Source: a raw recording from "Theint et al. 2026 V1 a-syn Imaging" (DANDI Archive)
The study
The authors inject alpha-synuclein pre-formed fibrils, which seed aggregates, or a control solution into primary visual cortex (V1) of Thy1-jRGECO1a mice, and image spontaneous and visually evoked activity through a cranial window over the following months, as a model relevant to Lewy body dementias.

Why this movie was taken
It is one of many recordings collected across mice, months and visual conditions. This awake, head-fixed mouse was imaged 4 months after injection; the file does not say which injection it got. jRGECO1a brightens in neurons and their processes when they fire; it does not report aggregates. Left: fluorescence. Right: dF/F of the same field against each pixel's 30th percentile, 0% black to +68% white; faint flickering grain is photon noise. By protocol, gratings drifting in one of 8 directions were shown to the opposite eye for 1 s, with 3 s of gray between; onsets and directions are not recorded. Upper-layer V1, 1.1 µm pixels, 10 Hz raw, 4 frames averaged (0.4 s per movie frame), a 59.6 s excerpt (raw frames 572-1171 of 1500). Frames are rigidly aligned; depth motion and bleaching are uncorrected. The picture may be rotated or mirrored.

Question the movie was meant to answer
Which neurons or processes change in activity during grating viewing, when, and how strongly?

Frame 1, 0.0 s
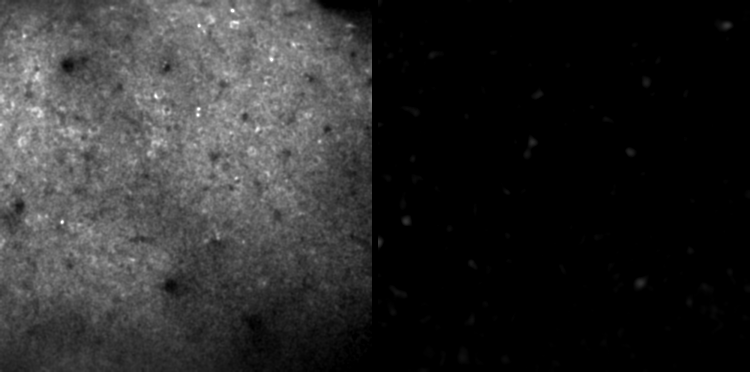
The tissue is upper-layer visual cortex, where excitatory neurons sit in a dense felt of dendrites and axons. In Thy1-jRGECO1a mice, mainly excitatory pyramidal cells carry the sensor. Each burst of spikes opens voltage-gated calcium channels, and the calcium that enters binds jRGECO1a and brightens it within tens of milliseconds. In V1 of these transgenic lines the signal then halves in only about 110-180 ms [PMC6181368], so one 0.4 s frame gap is long enough for most of it to clear unless spiking continues. Many mouse V1 neurons prefer particular grating directions, so each 1 s stimulus should recruit a different sparse subset, against spontaneous and arousal-driven firing. The experiment asks whether seeded alpha-synuclein pathology alters that activity; this mouse's injection is unknown.

Faint rings among the mottled neuropil are probably somata whose nuclei exclude the sensor. The large unlabelled gaps are probably blood vessels; smaller ones could be capillaries or unlabelled cells. The few intensely bright puncta are probably sensor accumulated in lysosomes, known from these lines [PMC6181368]; they cannot be read as firing or as synuclein aggregates.

The network is in a quiet trough: neuropil sits about 7% below its reference level, and only a scattering of roughly soma-sized spots, including a close pair in the close-up, rise weakly in dF/F. One frame cannot separate sparse spontaneous firing from fading transients or a grating response.

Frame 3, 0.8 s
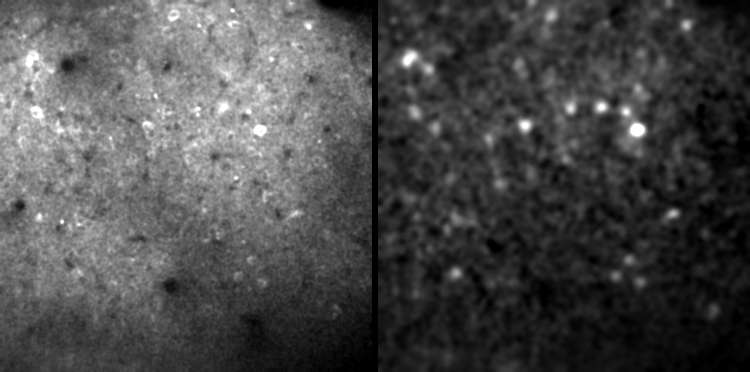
The cortical network leaves its quiet state within 0.8 s, as individual neurons fire first and a field-wide rise in activity follows. By 0.4 s, one ring-shaped soma is already strongly bright in jRGECO1a and two neighbours rise more weakly. By 0.8 s these have strengthened, and about a dozen somata, including two more nearby and a cluster across the field, stand out from their surroundings. The strongest cell is at the dF/F ceiling, probably because a burst of spikes is loading calcium faster than pumps can clear it.

Neuropil goes from about 7% below its reference at 0.0 s to 13% above it at 0.8 s across the whole field, though less toward the lower edge, which suggests that many dendrites and axons share input. In other V1 work such neuropil swings are coherent over at least 200 µm [PMC5519560]. A grating onset could do this, but so could a rise in arousal. The cells' arc-like arrangement need not mean direct connections.

The dark gaps keep their contrast through the rise, so a large shift in focal depth is not needed to explain it.

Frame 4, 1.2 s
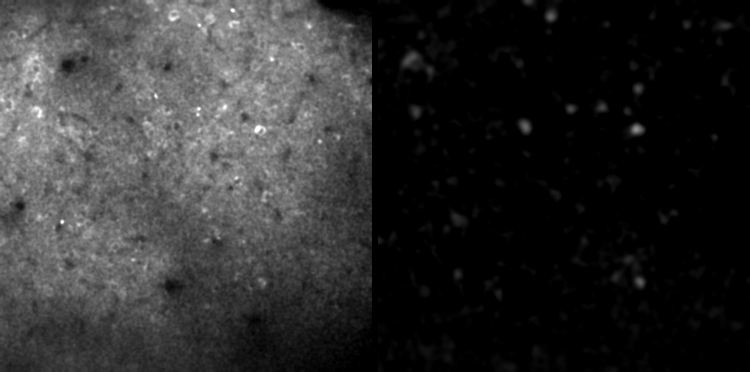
The most active neurons have probably stopped their bursts and begun clearing calcium. The ring-shaped soma that was at the dF/F ceiling falls to about half of it or less, and its neighbours in the arc dim too, yet most still stand above the surrounding neuropil. The half-decay of 110-180 ms known for Thy1-jRGECO1a neurons in V1 [PMC6181368] would remove most of the signal in 0.4 s once spikes stop, so a cell that keeps a third or more probably fired on into the interval.

The neuropil falls from 13% above its reference to about 3% below it almost everywhere at once. A drop of this speed is within reach of the sensor if input to many dendrites and axons ends together, as after a shared visual or arousal-driven volley. Rings fade from the fluorescence as well, as expected when resting somata are barely brighter than the felt around them. The dark gaps and bright puncta hold steady, so the tissue has not moved far through the focal plane, though a small shift cannot be excluded.

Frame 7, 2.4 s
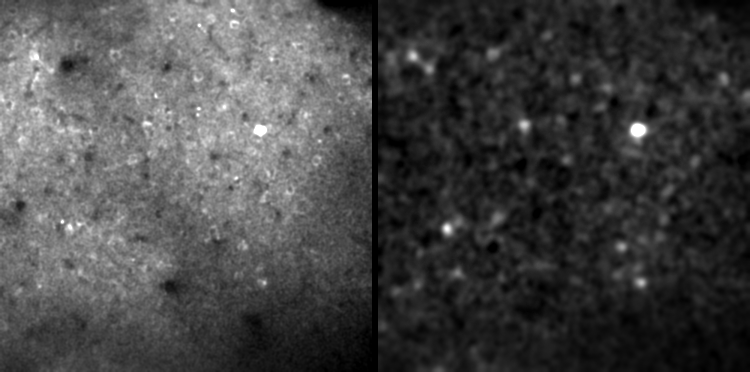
The ring-shaped neuron that hit the dF/F ceiling earlier fires again in a fresh burst. It is near baseline at 1.6 s, recovers modestly at 2.0 s, then saturates at 2.4 s, far above its neighbours, so a general change in brightness cannot explain it. Its ring outline stays in the same place throughout. Its dark centre fills in at the peak, probably because intense cytoplasmic signal blurs across the sensor-free nucleus.

Other neurons fire more briefly or less strongly. A soma below it brightens only at 1.6 s, just as the ring cell dims, so the two take turns. By 2.4 s a soma beside a bright punctum, a distant pair and a soma near the lower edge are also active.

The neuropil rises field-wide again at 2.4 s, to about 10% above its reference and about as much toward the lower edge as elsewhere, so many processes again share input. Gratings start every 4 s, so two rises 1.6 s apart cannot both be onsets; a response to grating offset, or arousal, could account for one of them.

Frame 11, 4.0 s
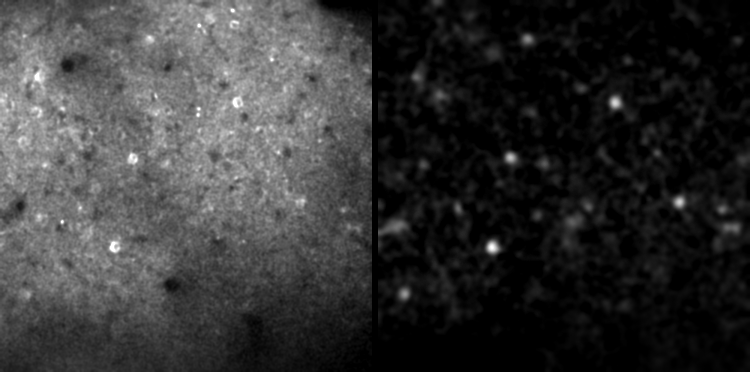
The set of active neurons turns over within about 1.5 s as some clear calcium and others start to fire. The saturated ring cell steps down at 2.8, 3.2 and 3.6 s to baseline at 4.0 s, with its outline still faintly visible. This stepwise fall looks like ending spikes and calcium clearance. The soma beside the bright punctum stays high at 2.8 s and then fades in the same way, and a soma near the lower edge peaks at the dF/F ceiling at 2.8 s and is gone by 4.0 s.

As they fade, another ring cell in the lower half rises from below baseline at 2.4 s, through a weak signal at 2.8 s, to the ceiling at 3.2 s, then dims only slightly by 4.0 s, so it probably keeps spiking. A neuron across the field strengthens from 3.2 s, and another lights up only at 4.0 s.

Neuropil peaks with this recruitment at 3.2 s, about 13% above its reference and strongest toward the lower and side parts of the field, then falls to about 2% by 4.0 s while the new cells stay bright. Their opposite course argues against general brightening. Without known onsets, a grating response cannot be assigned to this episode alone.

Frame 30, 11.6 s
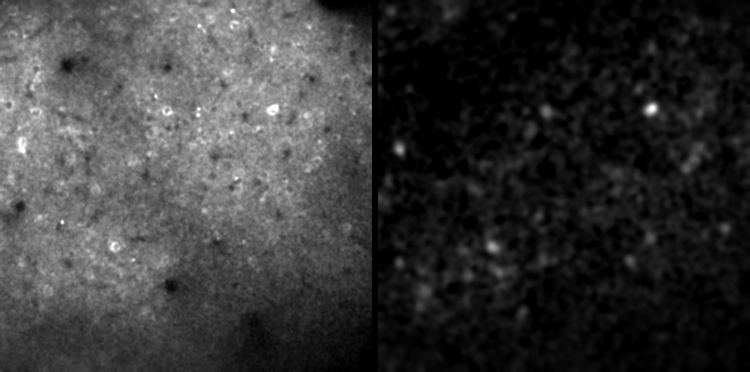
Sparse firing continues, with different neurons active at different moments and one neuron firing repeatedly. That neuron, the lower ring cell bright at 4.0 s, stays moderately active to 5.6 s, drops almost to baseline at 6.0 s, recovers, and holds near the dF/F ceiling from 7.6 to 9.6 s before dropping again at 10.0 s. Its ring stays visible throughout, so repeated bursts and calcium clearance explain this better than focus. Its two dips are 4 s apart, one grating cycle, and neuropil dips with it to about 5% and 7% below reference. That hints at visual pacing, though two dips cannot establish it.

Others are active more briefly. One soma is bright from 6.4 to 7.2 s, a central one reaches the ceiling at 8.4 s and fades over the next 0.8 s, and an upper one peaks at 8.8 s, lingers at 9.2 s and is gone by 10.0 s. At 11.2 s a new soma and one at the tissue's side flare. By 11.6 s an upper ring cell level with the paired puncta, modestly active at 8.0 s, is at the ceiling, and another neuron at the side has brightened.

Neuropil rises about 8% evenly across the field at 9.2 s, before the 10.0 s dip; at 11.6 s it is patchy and stronger in the lower half, so input there may differ by region.

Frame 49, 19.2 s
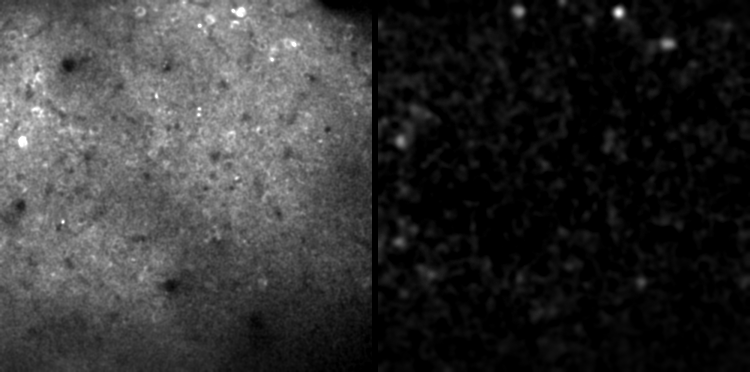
The population moves from scattered firing to its broadest recruitment since the opening surge, then into a deep quiet period. At 12.8 s the lower ring cell is again at the dF/F ceiling while the upper cell of 11.6 s fades. At 14.4 s two neurons, one below the lower ring cell and one above the paired puncta, saturate together. By 15.2 s about a dozen neurons stand out, including a saturated close pair, and a soma on the other side more than doubles in brightness, as neuropil runs about 9% above reference. Shared visual drive or arousal could recruit such a group.

From 16.0 s most of that group stops firing. Neuropil sinks over about 2 s, to about 15% below reference at 18.0 s, and returns to it by 19.2 s. The fall is gradual and field-wide while bright puncta and dark gaps keep their contrast, so shared input to dendrites and axons probably drops, and a large change in depth does not fit. The minimum comes 8 s, two grating cycles, after the dip at 10.0 s.

One soma near the brightest puncta does the opposite: it climbs at 15.6 s, saturates from 16.0 to 17.2 s, dims and saturates again at 19.2 s. Another at the tissue's side is active from about 18.4 s. Both probably fire during the lull.

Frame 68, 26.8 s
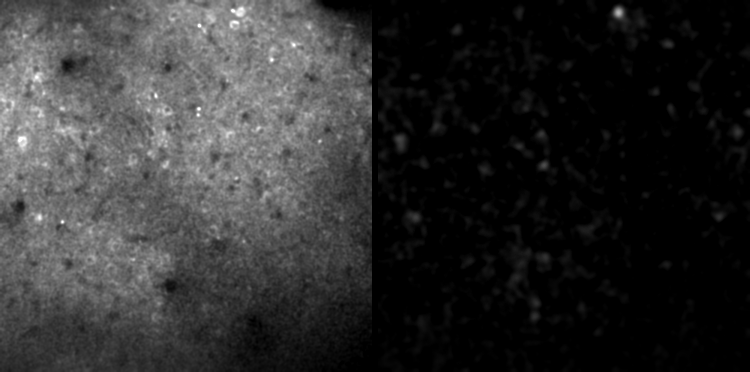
Small, changing groups of neurons fire, and the field then returns to near quiet. Two neighbouring somata are strongly active at 20.4 s and both are weak by 21.6 s. A group of three somata near the lower edge follows, active together at 22.0 and 22.4 s in a part of the tissue that had been quiet, then fading by 22.8-23.2 s. The shared timing suggests common input to that patch.

One soma near the paired puncta fires twice: it brightens at 22.4 s, falls, climbs to the dF/F ceiling at 24.4 s, holds a partial signal to 25.6 s and is back near baseline at 26.0 s. A lower neuron peaks at 24.4 s and again at 25.6 s, so it has probably fired two bursts rather than one longer one.

The soma near the brightest puncta is the most persistent. It stays active with repeated peaks to about 21.2 s, is weakly active from 23.2 to 24.4 s, drops to near baseline at 24.8 s and rises again by 26.8 s. Its ups and downs do not follow the neuropil, which runs 2-6% above reference from 23.2 to 26.4 s and then dips just below it. That independence, with steady landmarks around it, fits firing better than alternating focal depth. Without known onsets, none of these events can be tied to a grating individually.

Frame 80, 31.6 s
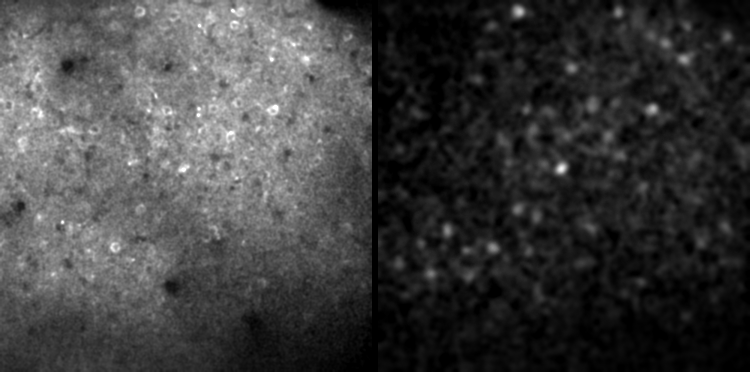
The network goes from near quiet through brief firing by a few cells at a time to a broader recruitment at 31.6 s. The best-supported burst is in a neuron at the tissue's side: its ring is visible at 26.8 s, it reaches the dF/F ceiling at 27.6 s, has already lost most of the signal at 28.0 s and is near baseline by 28.4 s with its ring still present. So fast a return fits a short spike burst and the quick calcium clearance of this mouse line. The lower ring cell fires at 28.4 s, is weak at 30.0 s though still faintly visible, and is active again at 31.6 s, so it has probably fired twice.

The soma near the brightest puncta also fires in separate episodes, peaking at 27.2, 28.8 and 31.6 s and near baseline at 30.0 s.

At 31.6 s about ten somata brighten, one strongly, and neuropil rises broadly to about 7% above reference. Shared visual input or arousal could explain this. Rings that newly sharpen then are as expected of somata filling with calcium; the dark gaps around them are unchanged, so a large depth shift is not part of it.

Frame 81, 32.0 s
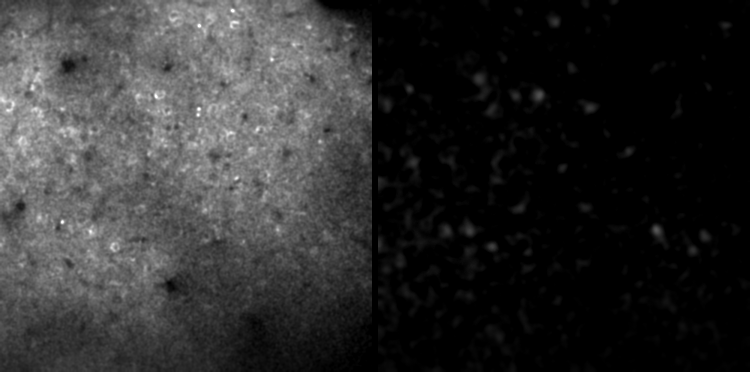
The recruitment ends within 0.4 s, probably because many neurons stop firing together and clear their calcium. The strongest soma drops from near the dF/F ceiling to a faint trace, and its cell body merges back into the neuropil, as do several other rings. In V1 of Thy1-jRGECO1a mice the signal halves in 110-180 ms [PMC6181368], so a single frame gap can remove four-fifths or more once spiking stops. At rest, many of these somata are barely brighter than the felt around them, so they lose their outline when calcium returns to baseline.

Neuropil falls from about 7% above reference to 2% below it across most of the field, least on the side away from the darkened corner, so shared input probably ends everywhere but slightly later or less completely on that side. The dark gaps and bright puncta keep their contrast, which argues against a large change in depth.

A ring cell beside a bright punctum rises modestly as the others fall, and one lower ring cell stays in view while its signal weakens to less than half, so firing has not stopped in every neuron. Whether the volley was a grating response cannot be told from this one event.

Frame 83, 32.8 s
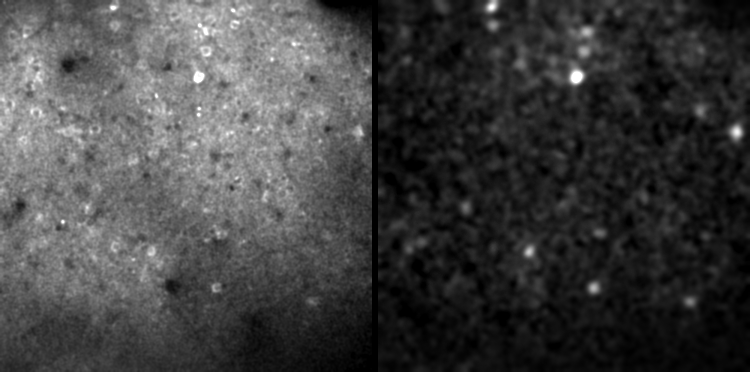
A few neurons fire strongly as the field emerges from a trough. At 32.4 s neuropil is still about 2% below reference. By 32.8 s one soma just above the paired puncta reaches the dF/F ceiling, about doubling its fluorescence, and separate cells near the field's edges and in the lower half brighten too. The neuropil rises only to about 8% above reference, so a field-wide change cannot explain the strongest cell. Its filled rather than ringed profile could reflect intense cytoplasmic calcium signal blurring over the nucleus, or a section through the soma's edge.

Several active cells had no visible outline at 32.0 or 32.4 s. That is expected if resting somata match the neuropil in brightness and become visible only when calcium rises. The paired puncta and the dark gaps are unchanged across these frames, so any depth shift is small. One lower ring cell persists and does not brighten, so recruitment is selective. Shared grating input or arousal remains possible but cannot be assigned from one volley.

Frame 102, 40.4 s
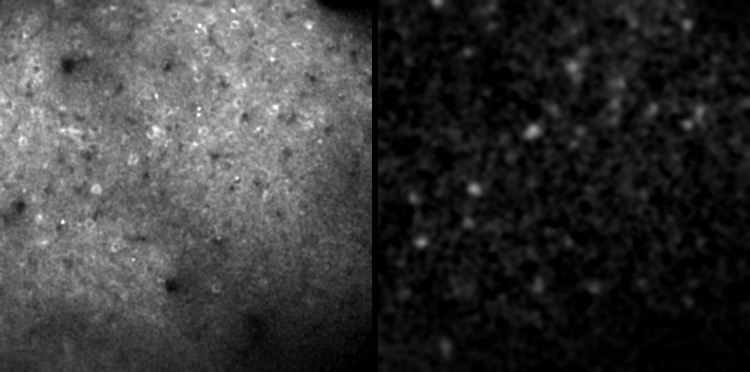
Firing passes among small sets of neurons, and the field ends in weak, scattered activity. A strong group comes first: at 33.2 s a neuron near the upper edge and two in the lower half join at high levels as those of 32.8 s fade, and neuropil climbs to about 13% above reference at 34.0-34.4 s. The upper-edge neuron holds at or near the dF/F ceiling from 33.2 to 34.4 s, sinks to about +20% by 35.2 s, and saturates again at 36.4-36.8 s. It never quite disappears and changes in steps, so two sustained bursts with clearance between them fit best.

The clearest single burst is in a ring-shaped cell above the paired puncta. It is moderately active at 32.8-33.2 s, at the ceiling at 38.0 and 38.4 s, still high at 38.8 s and weak by 39.2 s, with its ring visible at 40.4 s. At the peak a thin process continuous with the lower side of the soma lights up and then fades with it, most likely a proximal dendrite filling with calcium during strong spiking.

Other cells are briefer: four somata, three of them close neighbours, rise at 35.2 s, one of the three stays active at 36.8 s, and another soma is active at 36.8 and 39.2 s. The later bursts occur over modestly raised neuropil, and none can be tied to a grating on its own.

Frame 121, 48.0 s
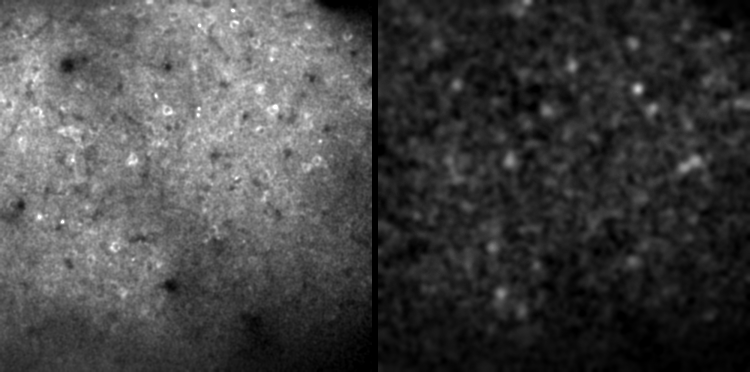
The cortical population swings between short quiet troughs and sparse firing. The ring cell above the paired puncta fires again at 40.8-41.2 s and is nearly back to baseline at 41.6 s, as neuropil drops to about 13% below reference at 42.0 s. One frame later the neuropil has rebounded to about 8% above reference and a soma in the lower half flares, only to lose nearly all its signal by 42.8 s. A second rebound follows at 43.2-43.6 s, before the field falls slightly below reference again at 44.0 s. The deep 42.0 s trough falls a whole number of 4 s grating cycles after those at 10.0 and 18.0 s, which hints at visual pacing.

At 45.6 s the cell above the paired puncta nears the dF/F ceiling once more with its dark nucleus intact, while neuropil is only about 4% above reference. Its signal is almost gone by 46.0 s and neuropil reaches about 11% below reference at 46.4 s, a fall that the quick calcium clearance of this line can explain. As that cell fades, a ring cell beside another bright punctum brightens briefly, so not every neuron follows the trough.

By 47.2-48.0 s neuropil is raised by about 8-10% and a different group is active, including one bright soma and an adjacent pair. Shared visual input or arousal could contribute.

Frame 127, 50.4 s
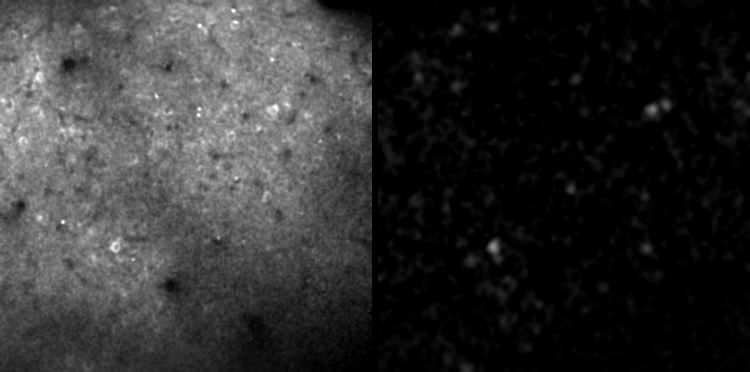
A few neurons fire in overlapping bursts over about 1.5 s, then the field settles back below its reference level. The clearest burst is in the upper ring cell level with the paired puncta, already outlined at 48.0 s: modest at 48.4 s, it reaches the dF/F ceiling at 48.8 s while neuropil rises only slightly. A cell between it and the tissue's other side strengthens from 48.4 s to a peak at 49.2 s, when several other somata join, and is nearly gone by 50.0 s.

The upper cell dims at 49.6 s and saturates again at 50.0 s with an adjacent spot, just as a nearby cell that was bright for two frames fades. With fixed landmarks steady, a second burst in one neuron while another clears its calcium explains this exchange best. Staggered peaks could reflect different response timing to shared visual or arousal drive; no grating onset is known.

Neuropil declines in steps from about 10% above reference at 49.2 s to just below it at 50.4 s, a gradual fading of shared activity. The upper cell and the lower ring cell keep their outlines and some excess signal, so calcium is probably still elevated there.

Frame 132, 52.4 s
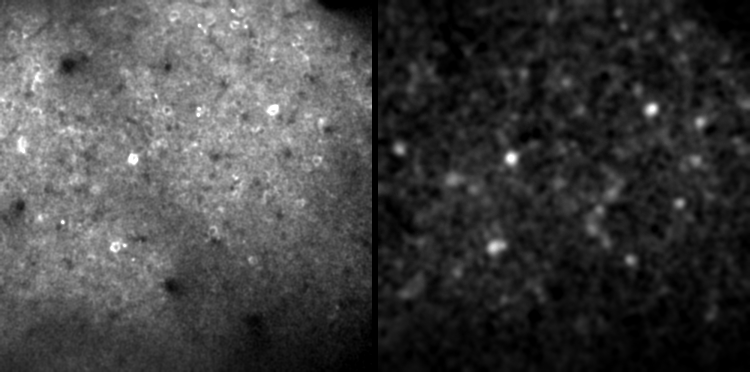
Several neurons fire as the field leaves its trough, and a process may be active too. The lower ring cell gives the best evidence: its outline persists throughout while its jRGECO1a signal stays moderate until 51.6 s, then reaches the dF/F ceiling at 52.0 s. New spikes explain this. By 52.4 s it has dimmed slightly and an adjacent small spot has brightened, perhaps a proximal dendrite or neighbour.

A central neuron, visible as a modestly active ring at 52.0 s, saturates at 52.4 s while neuropil changes far less, suggesting a burst. The upper ring cell level with the paired puncta sinks to baseline by 51.2-51.6 s, then climbs at 52.0 s to the ceiling at 52.4 s; calcium clearance followed by a fresh burst accounts for both its fading and its return.

At 51.6 s a row of three small spots brightens over quiet neuropil and is fading at 52.0 s. The two lower ones lie where the close pair saturated at 15.2 s, so the same structures fire again; they could be small neighbouring cells or parts of one dendrite or axon crossing the plane. Neuropil rises at 50.8 s and again from 52.0 s; neither rise can be assigned to a grating on its own.

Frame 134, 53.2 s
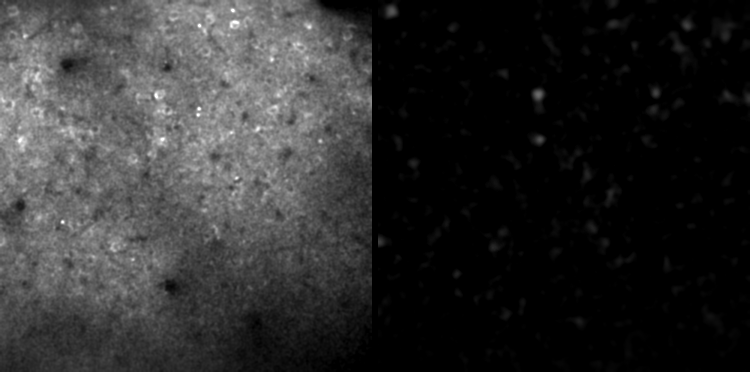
The two strongest neurons have ended their bursts and clear calcium, and the whole field follows them into a trough. By 52.8 s the central neuron and the upper ring cell have both dropped from the dF/F ceiling to partial levels with their outlines still visible, and by 53.2 s little excess signal is left in either. The lower ring cell dims too. At about 110-180 ms per halving [PMC6181368], clearance alone is fast enough for this.

Meanwhile other cells fire briefly as the neuropil falls: a soma near the upper edge, and a ring cell at the end of a short chain of spots. Two small spots also light up beside the paired puncta for this one frame. The paired puncta stay in place and the rest of the image is not doubled, so the new spots are probably neighbouring cells or processes, not a displaced copy.

By 53.2 s neuropil is about 3% below reference, down from about 8% above it 0.8 s earlier. Two somata stand out weakly, one of them the ring cell beside a bright punctum that also appeared in the 46.0 s dip. The punctum itself is unchanged, so this neuron may fire when the others fall quiet, though a slight focal shift could also help reveal it.

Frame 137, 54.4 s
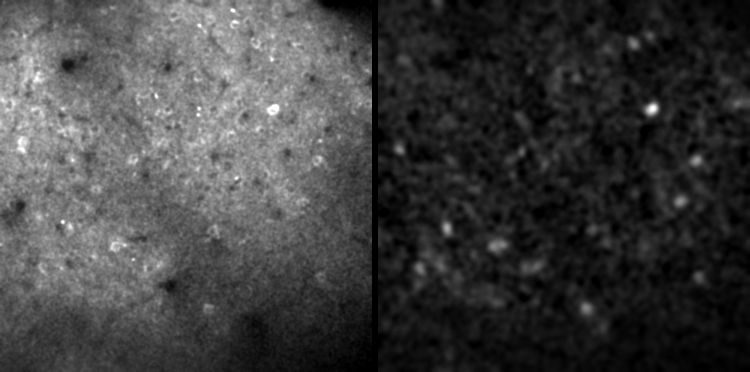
A few neurons fire strongly as the field recovers from its trough, with the clearest burst in the soma level with the paired puncta. This is the same upper ring cell that saturated at 52.4 s: it is close to baseline at 53.2 s, rises weakly at 53.6 s, reaches the dF/F ceiling at 54.0 s and stays there at 54.4 s. Neuropil dims slightly as the cell peaks, so general brightening cannot explain it. Holding the ceiling for two frames means that it keeps spiking, since a single burst would have largely cleared in 0.4 s.

The lower ring cell is outlined throughout and rises from a faint signal at 53.2 s to a moderate one by 53.6 s, then holds, so it too has fired again. A small soma beside a bright punctum, active early in the recording, strengthens to 54.4 s, when several other somata join and neuropil reaches about 7% above reference.

The two somata that stood out at 53.2 s return to background by 53.6 s as neuropil recovers. A repeat burst in the upper ring cell only 1.6 s after the last cannot be two grating onsets; different phases of one response, or ongoing spontaneous firing, remain possible.

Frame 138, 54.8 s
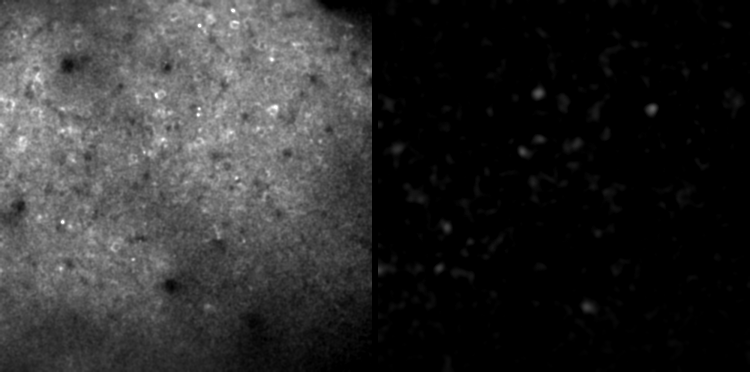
The cortex drops into another field-wide trough within 0.4 s, probably because shared input ends and calcium clears quickly. Neuropil falls from about 7% above reference to 3% below it in every part of the field. This is a change of about a tenth, and dark gaps and bright puncta keep their contrast through it, so tissue movement in depth is not needed.

The soma level with the paired puncta falls from the dF/F ceiling to a moderate level but remains in view, as do the spot beside the bright punctum and a soma near the lower edge. Their residual signal against such a low background suggests a few late spikes or calcium not yet cleared. The lower ring cell loses its excess signal while keeping a faint outline, as expected when it stops firing.

Meanwhile the ring cell beside a bright punctum, above and to the side of the paired puncta, rises modestly, with two small spots below it. It stood out in the 46.0 and 53.2 s dips too, while its neighbouring punctum did not change, so it probably fires as the others fall silent; a slight focal shift remains possible. No grating response can be assigned to this moment alone.

